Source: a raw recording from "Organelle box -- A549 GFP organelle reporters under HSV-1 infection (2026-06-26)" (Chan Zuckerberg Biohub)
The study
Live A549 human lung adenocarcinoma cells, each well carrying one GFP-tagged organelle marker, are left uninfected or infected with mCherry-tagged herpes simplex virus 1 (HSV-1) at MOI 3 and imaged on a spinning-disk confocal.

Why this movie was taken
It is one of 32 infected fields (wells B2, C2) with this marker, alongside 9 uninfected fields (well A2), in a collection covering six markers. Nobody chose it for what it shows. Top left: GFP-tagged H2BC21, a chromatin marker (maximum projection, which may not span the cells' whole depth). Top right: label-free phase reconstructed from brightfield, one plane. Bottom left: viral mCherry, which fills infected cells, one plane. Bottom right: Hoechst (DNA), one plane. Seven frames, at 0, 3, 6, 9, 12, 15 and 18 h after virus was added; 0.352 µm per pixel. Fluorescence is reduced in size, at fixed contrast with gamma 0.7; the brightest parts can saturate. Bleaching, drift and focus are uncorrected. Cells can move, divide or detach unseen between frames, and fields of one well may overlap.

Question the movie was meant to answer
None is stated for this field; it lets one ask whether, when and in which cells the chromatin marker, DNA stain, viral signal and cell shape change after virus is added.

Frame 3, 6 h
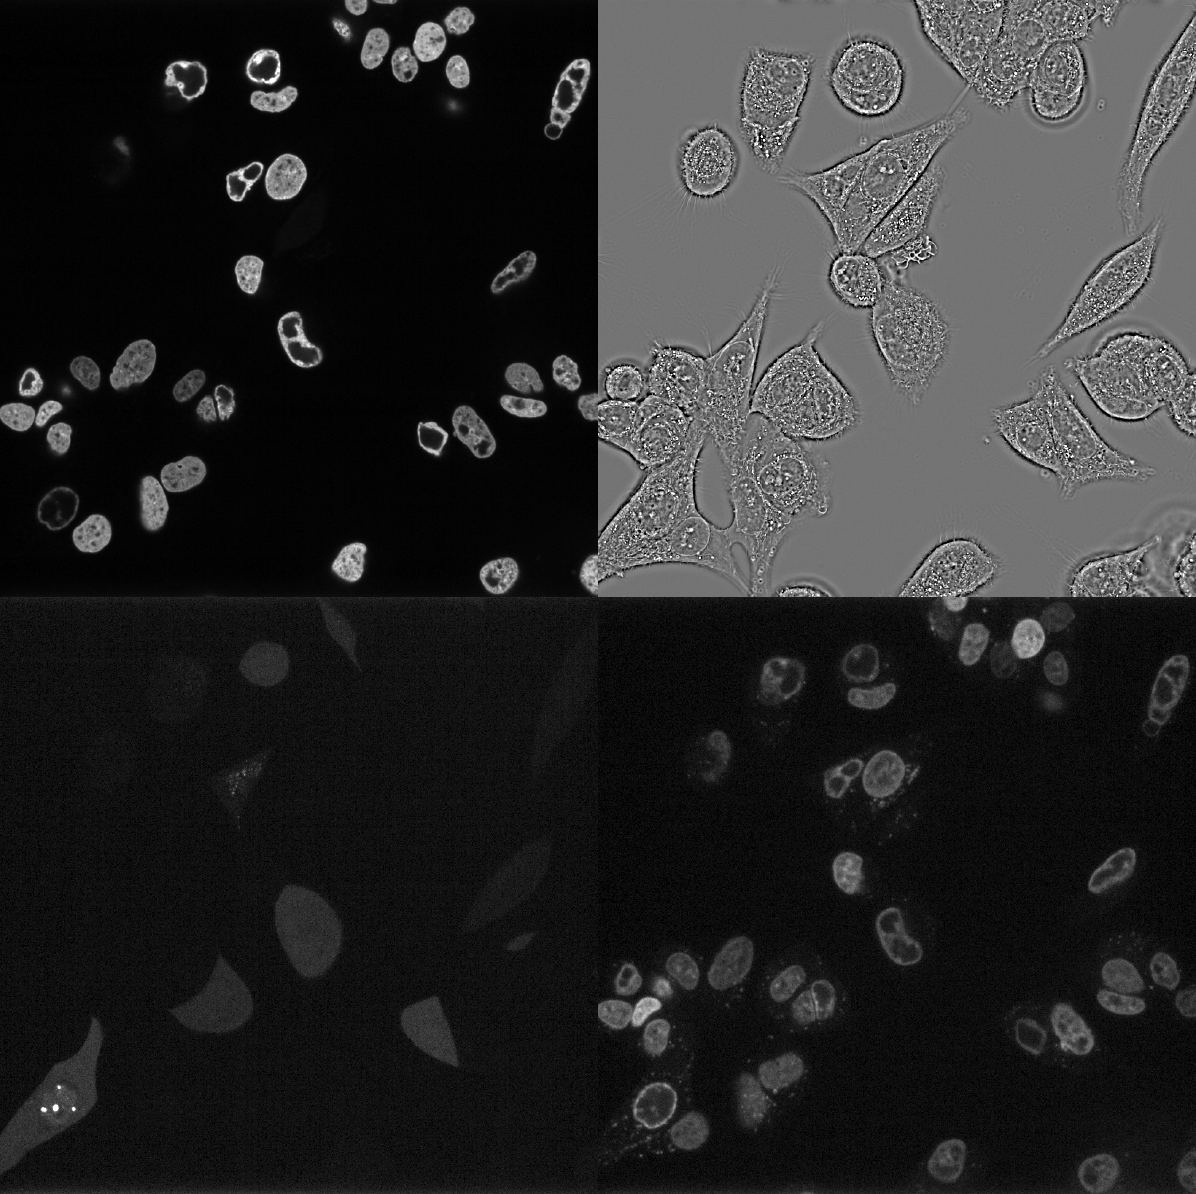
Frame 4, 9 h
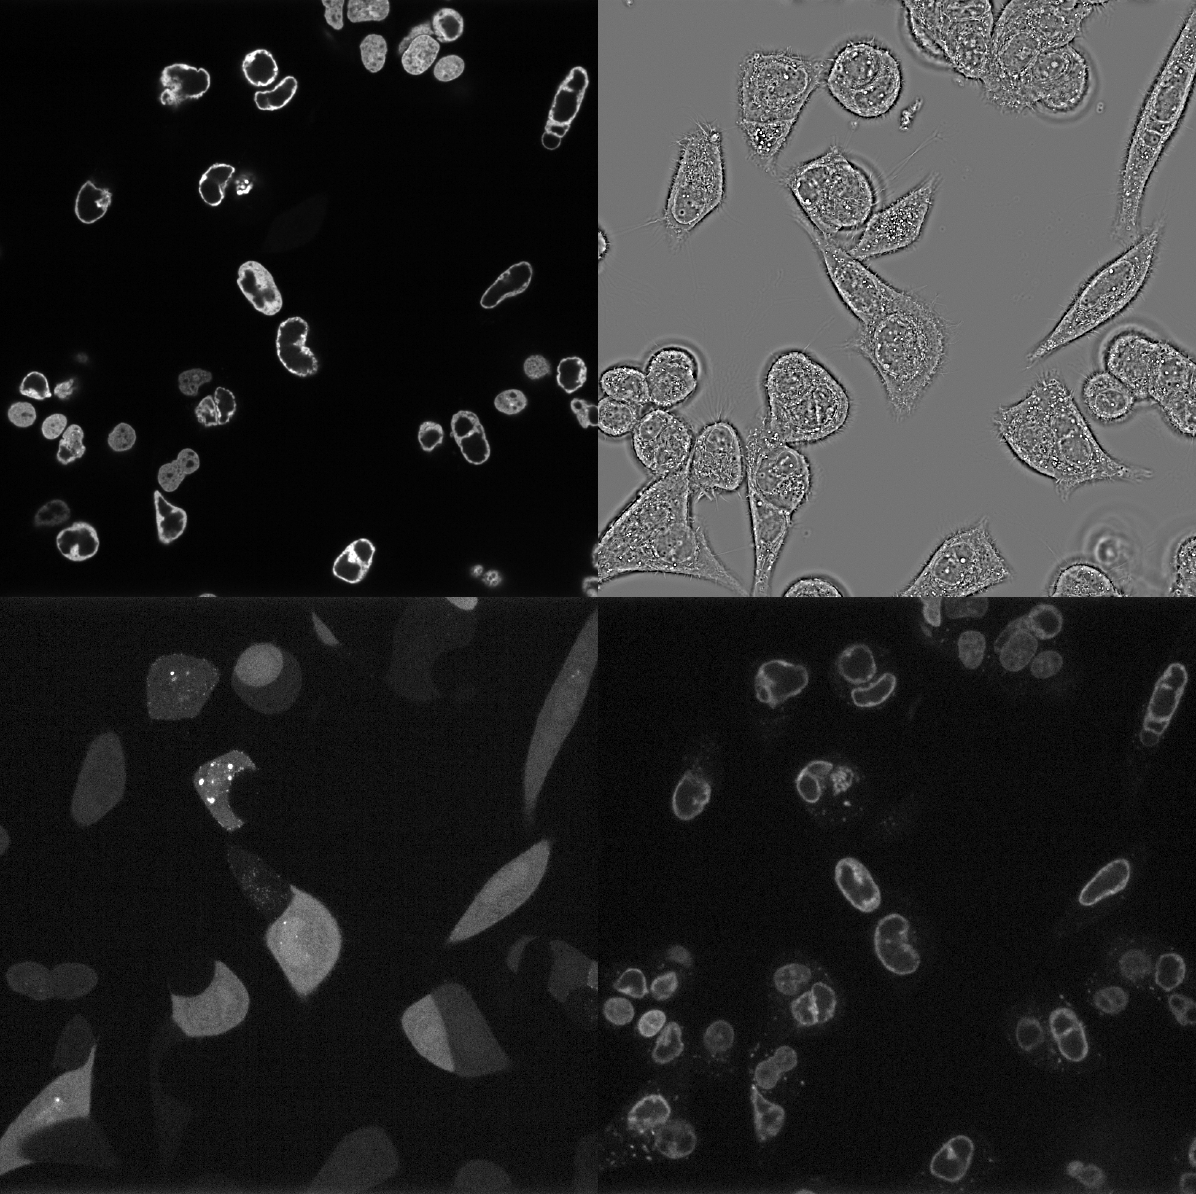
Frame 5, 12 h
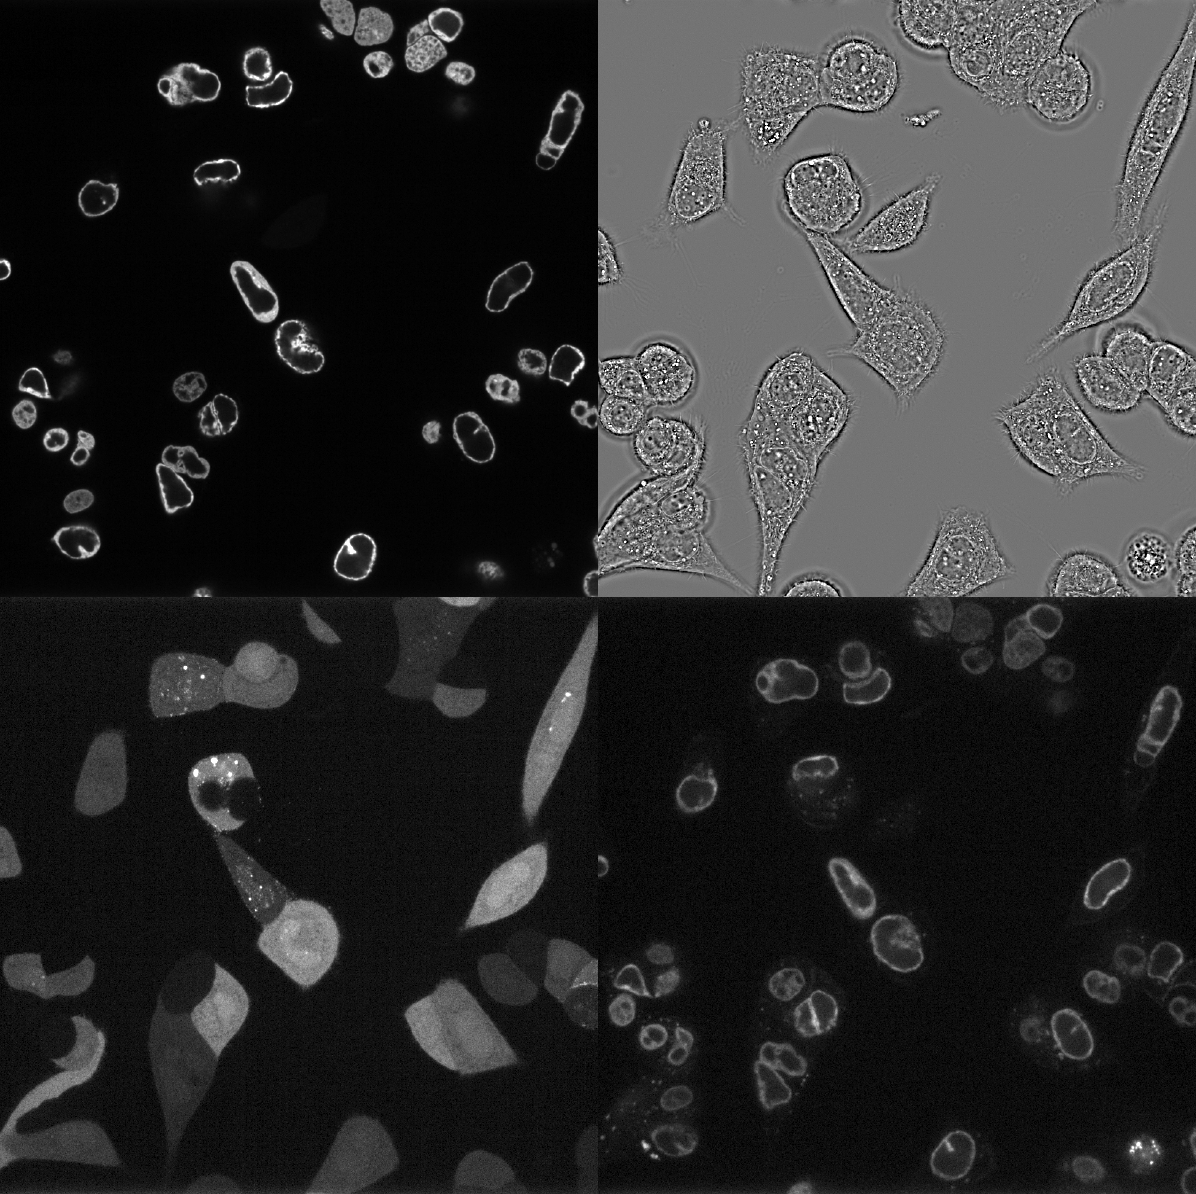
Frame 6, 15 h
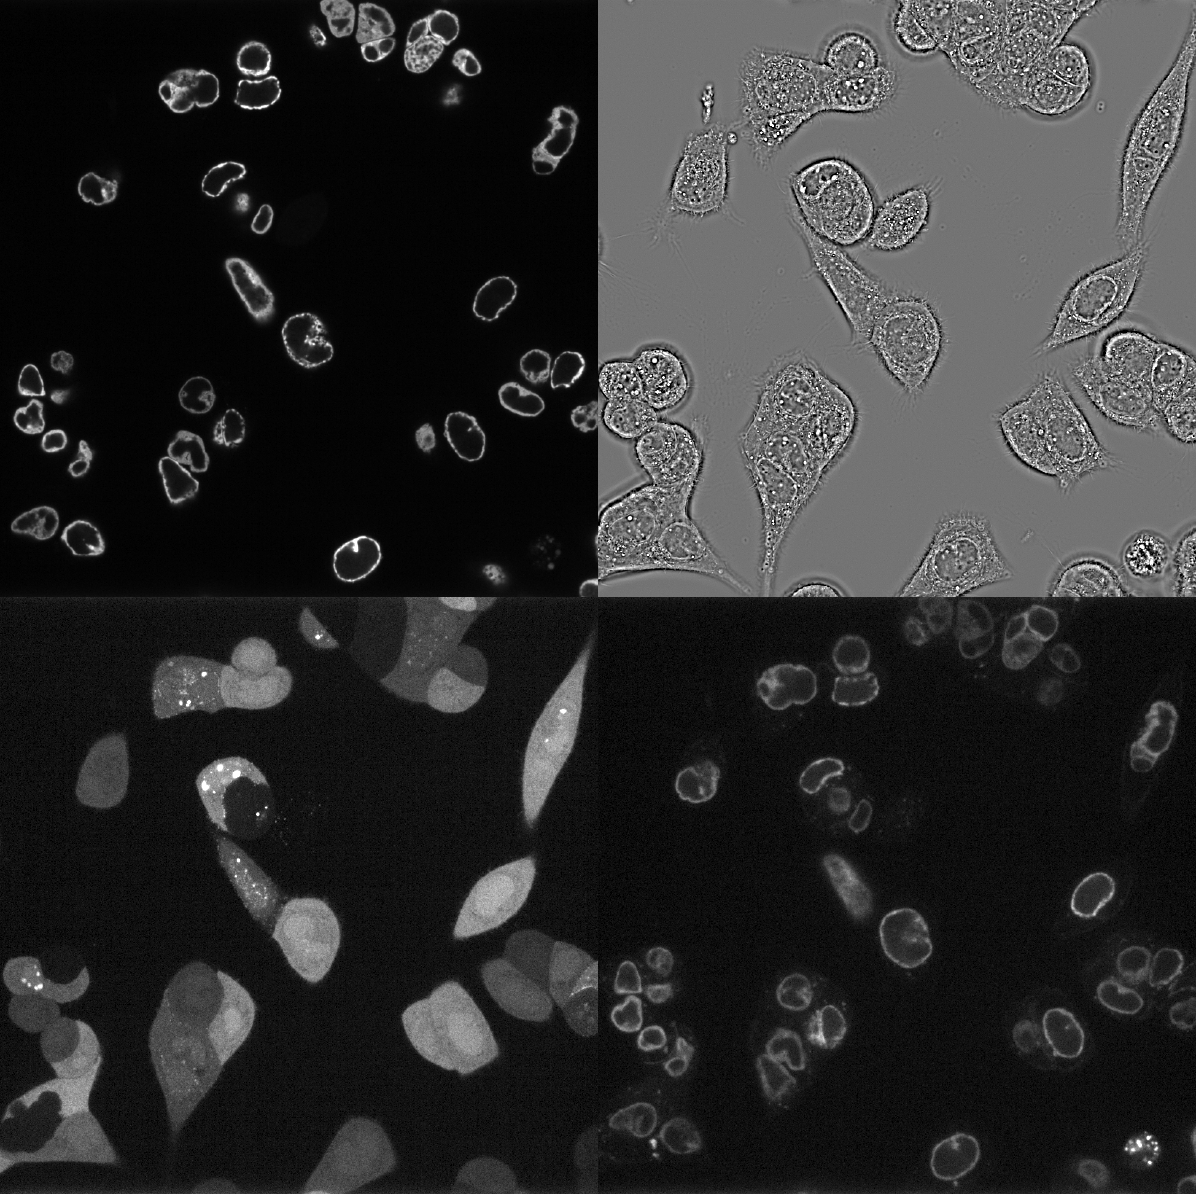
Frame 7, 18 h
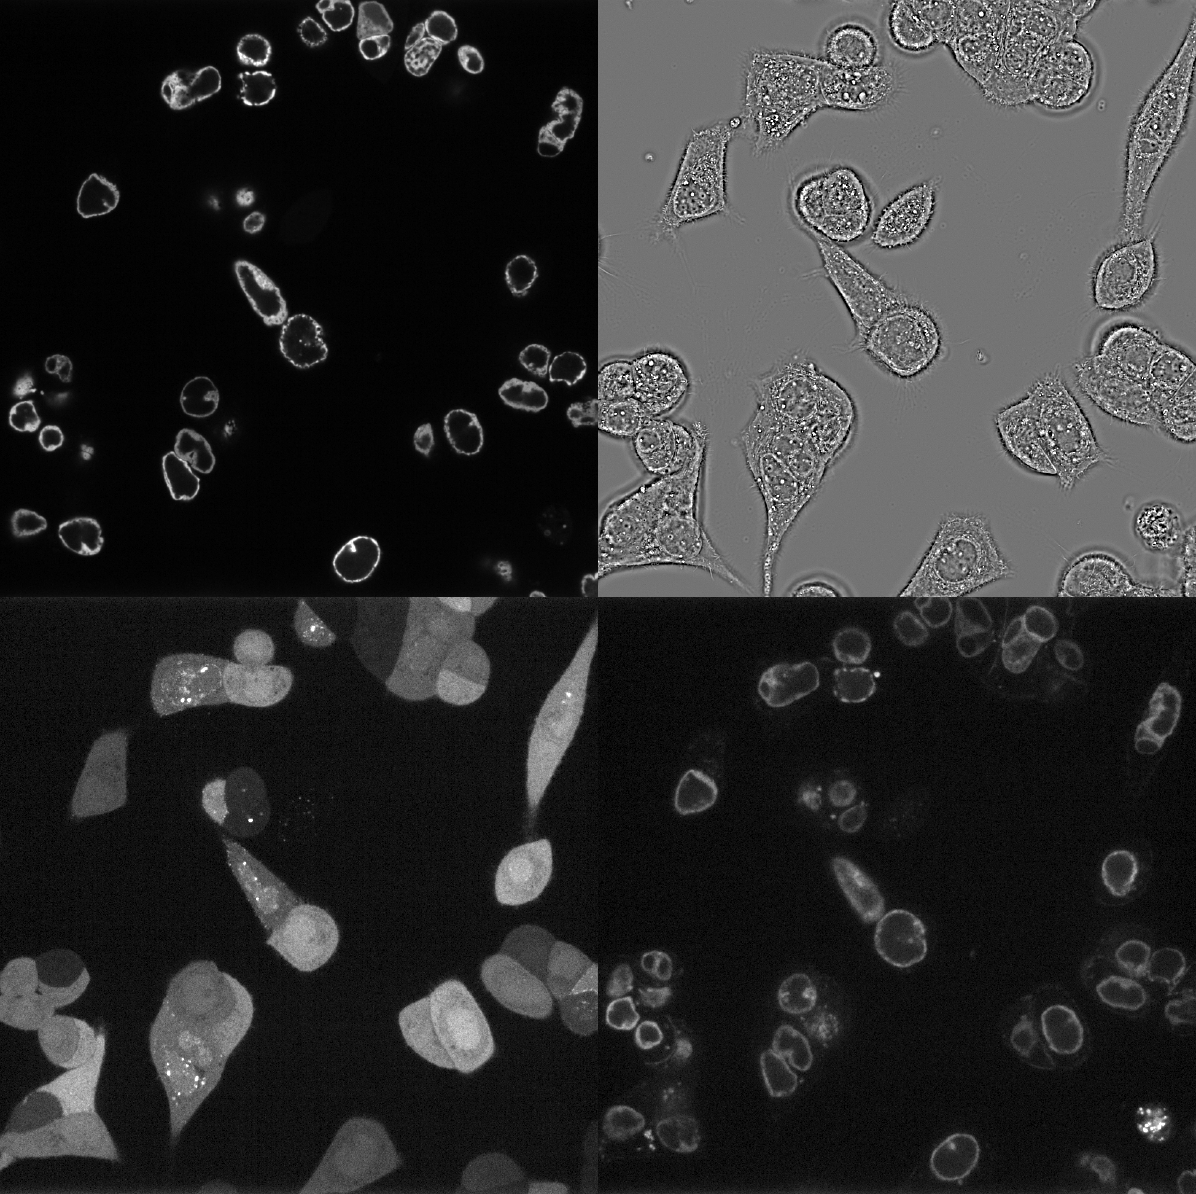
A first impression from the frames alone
MCherry puncta appear in a cell with no visible nucleus and no diffuse reporter. Frames: this body has no nucleus in H2B or Hoechst in any frame and never gains diffuse mCherry, yet sparse puncta appear within its outline late, clearest at 15 and 18 h, while the adjacent cell carries bright foci. Established knowledge: HSV-1 needs a nucleus to transcribe its genes. Inference: the puncta were probably made elsewhere and acquired, as virions, vesicles or debris from the neighbour. If so, the body is a natural reporter of cell-to-cell transfer uncoupled from viral expression. Autofluorescent granules are an alternative.

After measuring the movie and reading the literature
Nucleus-free cell gains viral-reporter dots late
One cell body with no visible nucleus hardly gained the virus's red reporter but became dotted with red specks by 15 hours, as did a few ordinary cells that were not yet making the reporter, so the specks probably came from infected cells nearby.

What cannot be tested here comes first: what the dots are, whether they sit on or in the cell, and which cell made them. Those need a z-stack, virus protein stains and faster imaging.

Herpes simplex virus needs a nucleus to express its genes (established knowledge), so a nucleus-free body in an infected culture can show what arrives from outside. The first reader found one, and it is real: even dim GFP and no nucleus in GFP projection, Hoechst or phase in 7 of 7 frames. It exists from 0 h, moves and retracts. How it lost its nucleus is unknown.

mCherry dots appear on it: 0 through 9 h, 2 at 12 h (weak), 12 at 15 h and 12 at 18 h inside the outline. Cell-free area has almost none. The listed start at 9 h is too early. Diffuse mCherry is at background to 12 h and about one grey level above it later.

Autofluorescence is unlikely: the body has no dots for 9 h, and 0 of 80 nucleated cells in two uninfected fields have three or more at 18 h. A weak overlap with Hoechst granules at 18 h (p=0.03) remains unexplained.

Nucleated cells without diffuse mCherry show the same dots, in a small sample: 4 of 4 at 18 h and 4 of 12 at 15 h, in two fields of well C2. On rounded cells the dots lie on the outline, as expected of particles landing from outside. In the main field there is no matching nucleated cell (0 of 1 at 15 h). Two nucleated cells at 6-9 h already had dots.

The best reading is that infected cells release mCherry-bearing particles which the body acquires. The reader's outside origin is supported. Its suggested source, the neighbour, is possible: dots lean towards infected cells at 15 h (p=0.007) but not clearly at 12 or 18 h, and almost every dotted cell is near an infected one. Arrival through the medium is not excluded. 'Uncoupled from viral expression' fits this body but is inferred.

In print, fluorescent HSV-1 particles have been filmed passing to an uninfected cell at about 14 h (PMC10883806), and enucleated cells take up labelled adenovirus (PMC8826800). New here is only the recipient: a single spontaneous cytoplast. Mixing cytoplasts with infected cells, with capsid and glycoprotein stains in 3D, would test it.

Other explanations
1. Local hand-over from the touching infected neighbours rather than particles from the medium (~45%, a sub-case of outside origin): for, dots lean towards positive cells at 15 h (p=0.007) and the gap is 1 px; nearly all dotted negative cells lie within 30 px (~10 um) of a positive cell. Against: dots also at 18 h without lean (p=0.16); one of two cells >40 px away has 3 dots at 15 h. Too few distant cells remain to decide.
2. Neighbour's processes or dots overlapping the outline (~8%): possible at the edge at 15 h; against, dots deep inside (up to 16-18 px) at 15 and 18 h.
3. Autofluorescent granules (~4%): against, none at 0-9 h in the same body and none like it in uninfected cells. For, p=0.03 Hoechst overlap at 18 h, which could also be uptake into granules.
4. Nucleus outside the imaged depth (~5%): against, 7 projections and 7 Hoechst planes; for, the projection may not span the cell.
5. Expression inside from inherited RNA or protein (~5%): the tiny diffuse excess at 15-18 h is for it; dots on the outline of negative nucleated cells are against it.
6. Input virus becoming visible late (~3%): no dots for 9 h.

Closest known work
Nearest, PMC10883806 (opened in passages): mRFP-VP26 HSV-1 particles pass from infected to uninfected Vero cells at ~14 hpi; the recipient shows nuclear capsid protein ~4 h later. Same: timing, dots on a non-expressing cell beside an infected one. Differs: nucleated recipient, known tags, frequent imaging, transfer seen directly.
PMC8826800 (opened in passages): enucleated U2OS cells, and cited earlier work in enucleated A549, take up labelled adenovirus. Differs: adenovirus, input virus, artificial enucleation.
PMC4822280 (abstract only): vesicles in HSV-1 infection, for the vesicle rival. PMC12341899 (abstract only): enucleated cells keep moving.
Left as new: one spontaneous cytoplast as recipient in an HSV-1 culture; not found in the searches made.

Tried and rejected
Withdrawn from the first version: 'any mCherry-negative cell' and 'isolated cells collect dots too' (the count in a check does not support them). A spot count that read the main movie every time was discarded and rerun. A stricter mask missed the body at 18 h; fixed in a check. Rim test in the body uninformative. Hoechst bleed-through not supported, with p=0.03 at 18 h left open. Could the data handling have made it? mCherry is one plane, so dots are not a projection product, but height is lost and overlying processes cannot be excluded. GFP is a projection that may miss depth, so 'no nucleus' is strong but not absolute. Resizing and gamma change dot size and brightness, and fixed contrast applies to all frames, so they cannot explain 0 to 12 dots or the difference from uninfected wells. Infected and uninfected cells are in different wells (A2 against B2, C2).

